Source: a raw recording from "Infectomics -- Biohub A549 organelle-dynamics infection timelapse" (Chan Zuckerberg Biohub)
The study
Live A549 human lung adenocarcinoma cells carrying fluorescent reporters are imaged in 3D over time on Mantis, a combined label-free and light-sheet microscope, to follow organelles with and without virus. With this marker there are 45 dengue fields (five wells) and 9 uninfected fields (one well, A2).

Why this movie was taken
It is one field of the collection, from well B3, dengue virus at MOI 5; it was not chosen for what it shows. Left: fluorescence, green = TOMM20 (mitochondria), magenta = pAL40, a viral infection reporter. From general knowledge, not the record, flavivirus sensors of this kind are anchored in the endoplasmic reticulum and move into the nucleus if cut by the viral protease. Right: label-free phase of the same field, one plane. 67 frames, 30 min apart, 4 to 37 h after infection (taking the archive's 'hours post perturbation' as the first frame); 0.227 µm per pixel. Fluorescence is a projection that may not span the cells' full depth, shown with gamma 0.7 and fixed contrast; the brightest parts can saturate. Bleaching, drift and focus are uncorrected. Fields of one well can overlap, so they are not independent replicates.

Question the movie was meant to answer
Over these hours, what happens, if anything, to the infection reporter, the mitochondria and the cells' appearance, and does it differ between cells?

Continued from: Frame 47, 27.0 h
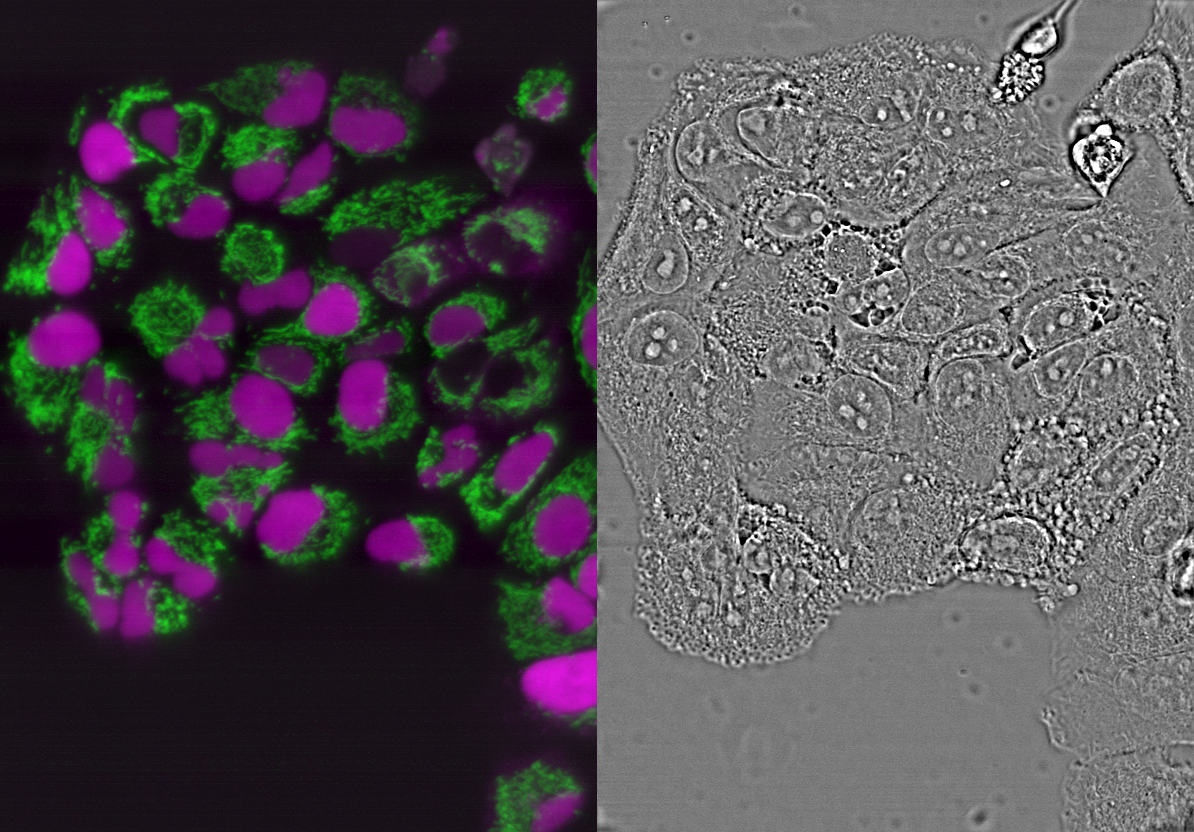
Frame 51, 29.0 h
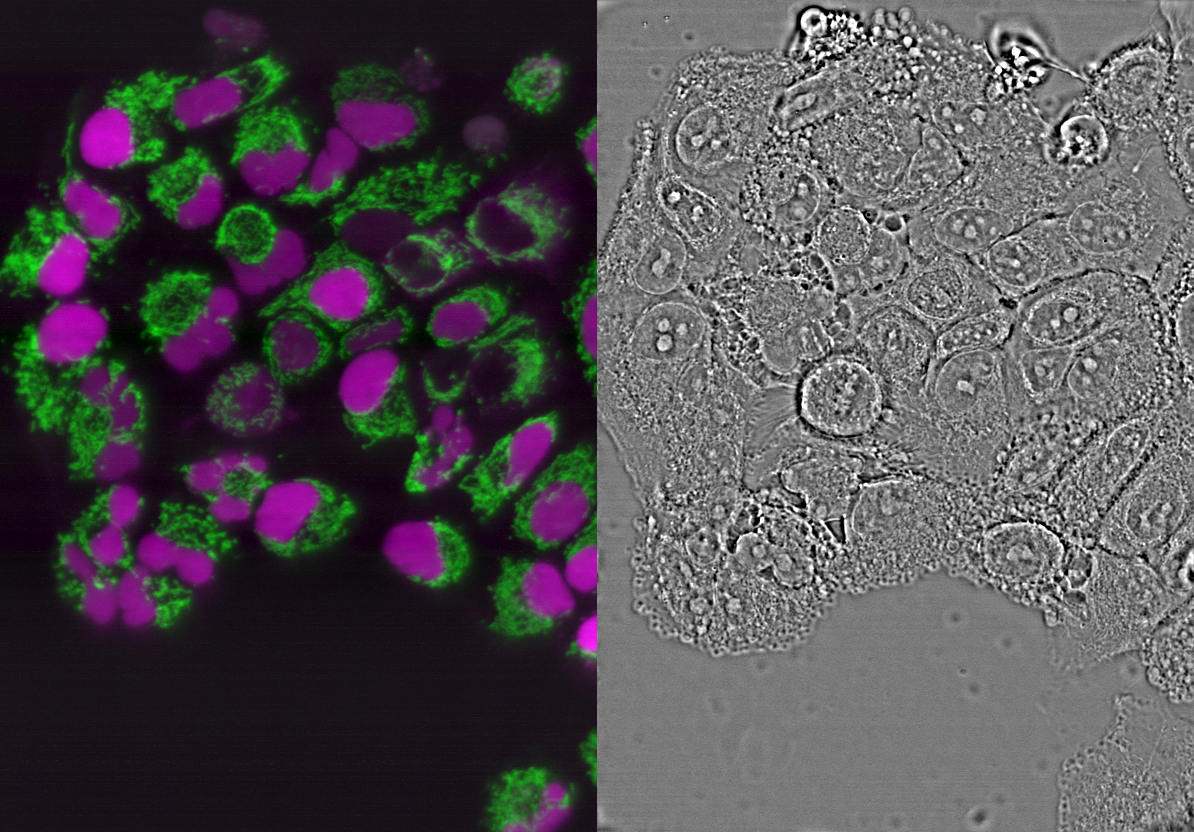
Division and death again occur side by side, both from cells with reporter-filled nuclei. A central cell keeps a bright, oval nucleus through 28.0 h. By 28.5 h it domes up, leaving retraction fibres, as pAL40 spreads through the cytoplasm, and at 29.0 h it is a compact sphere with TOMM20 in short, scattered pieces. This fits mitotic entry, envelope breakdown and mitochondrial fission, though the cell has not yet divided.

At the upper margin, a cell collapses by 27.5 h: its nucleus shrinks, refractile blebs erupt and its TOMM20 network disappears by 28.0 h, before the remaining pAL40 fades. This is a fourth apoptosis-like death. From 28.0 h an upper-left neighbour, itself reporter-filled, stretches its mitochondria toward the gap and by 29.0 h its nucleus has moved into it, so the island edge closes over the loss by migration. The earlier upper-right remnant condenses into a small sphere that has lost TOMM20, further supporting death there.

Elsewhere, compact mitochondrial masses indent several bright nuclei, most clearly near the lower edge, while TOMM20 still marks networks. The unfilled cells on the right remain dim, so the cell-to-cell difference persists.

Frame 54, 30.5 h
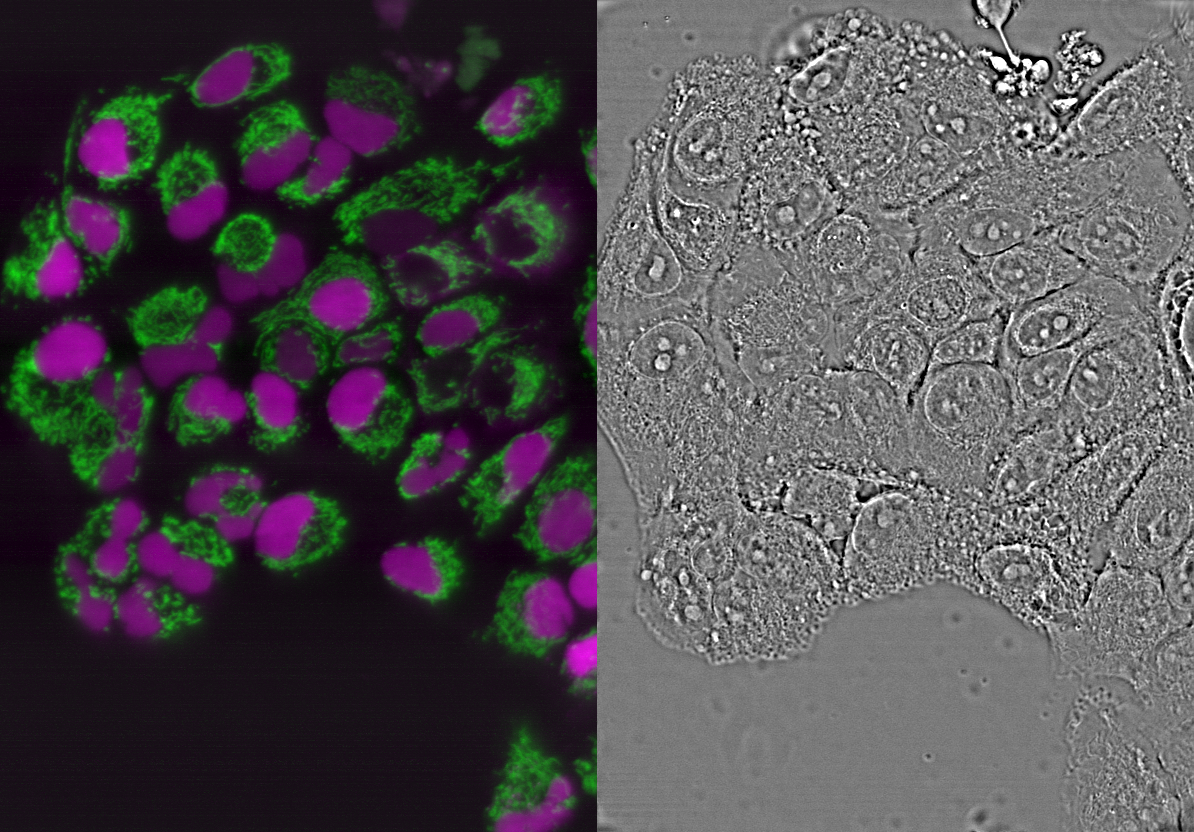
The central sphere was in mitosis, as suspected, and its daughters quickly rebuild interphase organisation. They are separate by 29.5 h with pAL40 already gathering in their nuclei, and the nuclei fill by 30.0 h, again consistent with import of a soluble pool. TOMM20's short, scattered pieces become dense networks beside the nuclei by 30.5 h as the cells flatten. One daughter's nucleus, fairly round at 30.0 h, is visibly lobed by 30.5 h. Lobing can therefore follow nuclear re-formation, perhaps through perinuclear crowding, though early-G1 reshaping remains possible.

The dead upper-right sphere breaks up from 29.5 h, losing pAL40 and leaving granular remains against the margin, as expected of late rupture of an apoptotic remnant. A separate granular cluster with diffuse signal in the TOMM20 channel appears just outside the margin at 30.0 h; it could be part of that cell or debris from elsewhere, and the signal is probably autofluorescence or degraded material rather than mitochondria.

Bleb-like vesicles recede between central-left and lower-left cells without mitochondrial loss, so that surface stress is reversible. The unfilled right-hand cells stay dim, even as reporter-filled cells continue dividing.

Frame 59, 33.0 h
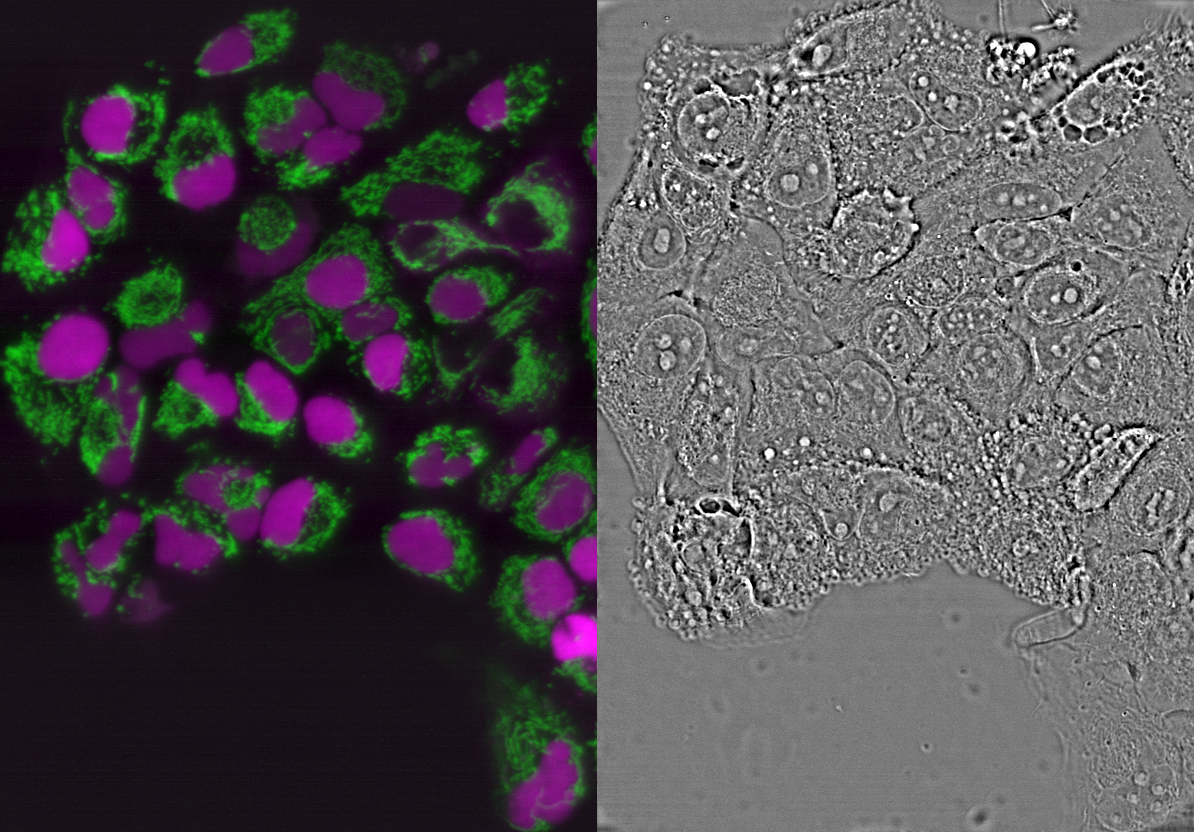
Stress now appears in several reporter-filled cells at once, while one still divides normally. A central cell empties its bright nucleus by 31.0 h as mitochondria scatter, is two daughters at 31.5 h, and both refill by 32.0 h, again fitting import of a soluble pool. Mitochondrial crescents re-form beside their nuclei.

By contrast, the central cell with the compact mitochondrial ball abruptly retracts and blebs at 33.0 h as its lobed nuclear pAL40 fades. TOMM20 dims but stays massed rather than dispersing, so early death or envelope leakage fits better than mitosis. A lower-left cell loses nearly all TOMM20 and most reporter at 33.0 h, amid vesicles and folds developing since 31.5 h, suggesting death; a lower-right cell also contracts as its nuclear signal shrinks.

Large vacuoles surround the upper-right nucleus from 32.0 h and the upper-left one from 32.5 h, yet both keep reporter and mitochondria. Swollen ER or endosomes are possible, and earlier vacuoles reversed. The unfilled right-hand cells retain dark nuclei and threaded mitochondria, so this stress is not island-wide.

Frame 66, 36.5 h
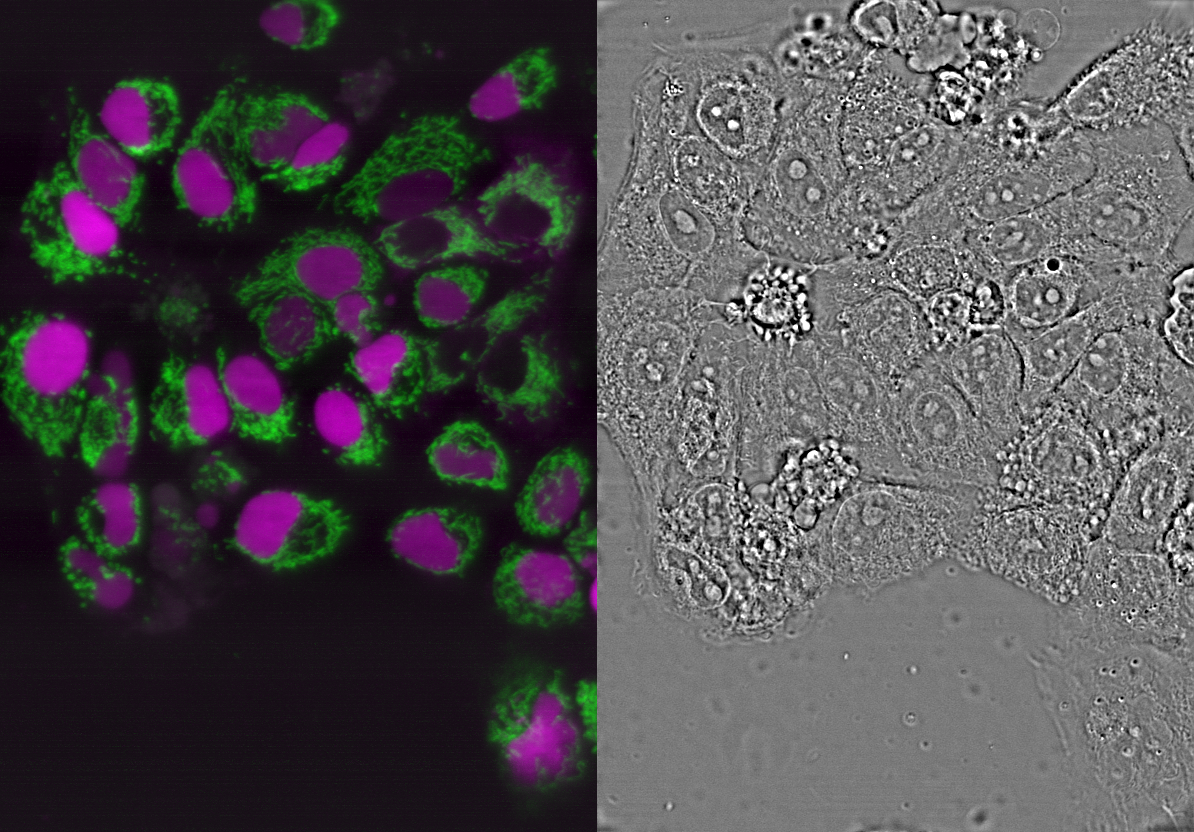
Death now outpaces division in the island: reporter-filled cells fail one after another and none clearly divides. The cell with the compact mitochondrial ball, already retracting at 33.0 h, loses most of its pAL40 and TOMM20 by 33.5 h and the rest by 34.0 h, so death fits and mitosis does not. The elongated lower-right cell that contracted at 33.0 h has lost both reporters by 33.5 h, leaving vesicles; it belonged to the blebbing pair, whose other member survives. An upper-margin cell shrinks at 34.0 h and is a cluster of blebs by 34.5 h. The central-left cell, its mitochondria massed since 27.0 h, keeps its lobed nucleus through 35.0 h, then within 30 min blebs and loses pAL40. At the same time a lower-left cell loses most nuclear reporter but keeps TOMM20 fragments until about 36.5 h, and its lower-central neighbour collapses at 36.5 h.

Long reorganisation followed by rapid collapse suggests accumulated stress triggering apoptosis, probably with membrane rupture releasing soluble reporter, although no death marker shows this. Several victims had lobed nuclei and compact mitochondria, perhaps reflecting advanced infection, but many bright cells survive with intact networks.

The upper-right and upper-left vacuoles disappear and both cells are still alive, so vacuolation was reversible. A small central cell begins blebbing at 36.5 h, its fate unclear. The unfilled right-hand cells still keep dark nuclei and threaded mitochondria.

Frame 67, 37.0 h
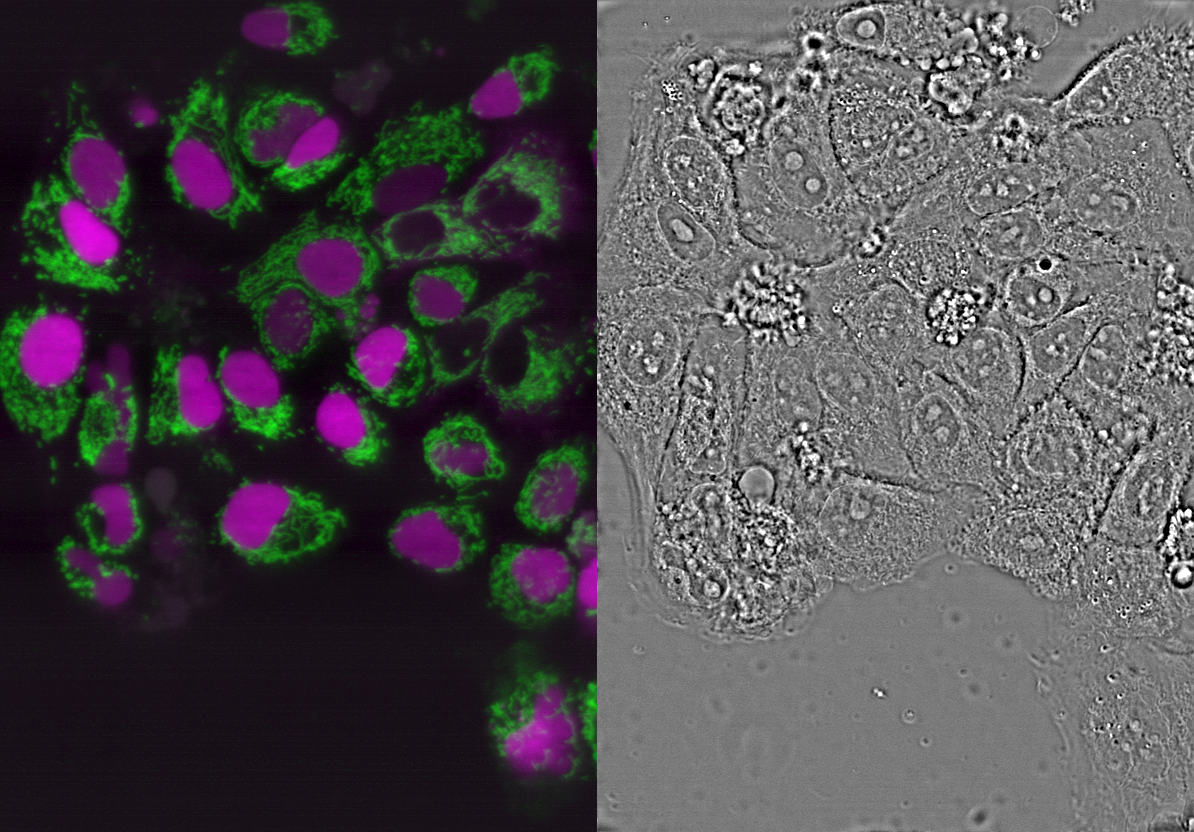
Death continues among the reporter-filled cells. An upper-left cell with a bright nucleus and dense mitochondria at 36.5 h is a blebbing cluster by 37.0 h, with its TOMM20 network gone and one small pAL40 body left. This is the cell that was ringed by vacuoles at 32.5 h and then cleared them, so recovering its appearance did not mean lasting survival. Losing both reporters within 30 min, without visible fragmentation first, fits sudden apoptosis-like collapse with leakage, though lifting out of the projection could add to the dimming. The small central cell that was blebbing at 36.5 h now condenses into granules as its reporter breaks into small bodies, so its fate looks like death. A cell at the right border also draws into refractile blebs. The central-left and lower-central remnants lose most of their last TOMM20.

Neighbours with equally filled nuclei keep intact networks, and right-hand unfilled cells keep dark nuclei and threads. Over the movie, nuclear pAL40 rises cell by cell, survives division as an importable pool and precedes many deaths without fixing their timing. Uninfected fields of the same experiment never fill their nuclei in this way and show only isolated collapses. This supports viral protease activity and a link between infection and death, but cleavage, infection and the cause of each death are not measured in single cells.

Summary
In this A549 island, the pAL40 reporter shifts into nuclei cell by cell while mitochondria stay networked and division continues. The first nuclei begin to rise at about 6.5 h and overtake their cytoplasm by about 7.0 h; gain is sustained by 10.0 h, and most nuclei are filled by 14.5–19.5 h. If pAL40 is an ER-anchored sensor, viral protease cutting followed by nuclear import would explain this; a similar sensor moved from about 8 h after dengue infection [PMC9640912]. Reporter-filled nuclei empty at mitosis and daughters refill, often within 30–60 min, as a soluble pool would. In contrast, an elongated cell with cytoplasmic reporter divides at 23.5 h and its daughters' nuclei stay dim. TOMM20 breaks into short pieces in mitotic cells, then re-forms networks.

Many filled nuclei become lobed beside compact mitochondrial masses from about 14.5 h. Blebs and vacuoles come and go. Apparent deaths begin with a cell retracting at 18.0 h, recur at 22.5, 24.5 and 27.5 h, and cluster from 33.0 to 37.0 h, when about nine more cells bleb, fade or lose both reporters, suggesting apoptosis followed by leakage.

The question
Largely, for the reporter. It becomes nuclear in most cells (compare 4.0, 12.5 and 19.5 h) but not all: a few right-hand cells keep dark nuclei to 37.0 h, some with little reporter anywhere, so they may be uninfected or poor expressers. In a second dengue field (well B2) nuclei fill on nearly the same schedule, while in three uninfected fields, all from well A2, nuclei stay mostly dark, including after division. The switch therefore goes with dengue exposure, although one control well and no independent infection marker limit the claim. Mitochondria gather or reposition in many filled cells (19.5, 27.0 h), without lasting fragmentation before collapse; survivors keep networks at 37.0 h. Overall TOMM20 signal falls by about 40%, but it falls similarly in the uninfected fields, so it is not evidence of mitochondrial loss. Appearance diverges: cells divide, bleb reversibly or die, mostly late (33.0–37.0 h), and filled nuclei do not predict when. The uninfected fields show continued division and only isolated collapses, so the late deaths probably reflect infection; without a death marker or more control wells this is not proven.

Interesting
1. Nuclei deform beside compact mitochondria, sometimes without a recent division. The B2 dengue field shows the same, while uninfected nuclei look mostly oval, though their dark outlines are harder to judge and mitochondrial caps occur without virus. Perinuclear viral membranes or centrosome-organised forces could press on nuclei. The association is fairly clear, the cause uncertain. At 37.0 h many survivors have oval nuclei, so lobed cells may die selectively or recover. Tracking nuclear shape with ER, lamin and centrosome markers, with and without virus, could separate these.

2. Reporter-filled cells keep dividing, as at 25.0 and 31.5 h. If they are infected, dengue does not impose a prompt cell-cycle block, and daughters could inherit viral products. I am confident of division, and fairly confident of infection given the dark uninfected nuclei. Staining tracked daughters for NS3 or double-stranded RNA, alongside a protease-resistant sensor, would test it.

3. Death is abrupt: several cells lose TOMM20 networks within 30–60 min, while other blebbing or vacuolated cells recover, at least for a time. One cell cleared its vacuoles after 33.0 h yet collapsed at 37.0 h, and two sisters of a long-blebbing lineage diverged, one dying at 33.5 h. This suggests a threshold switch, with moderate confidence given the 30 min interval. Faster imaging with caspase and membrane-integrity dyes, plus caspase inhibition, would test it.

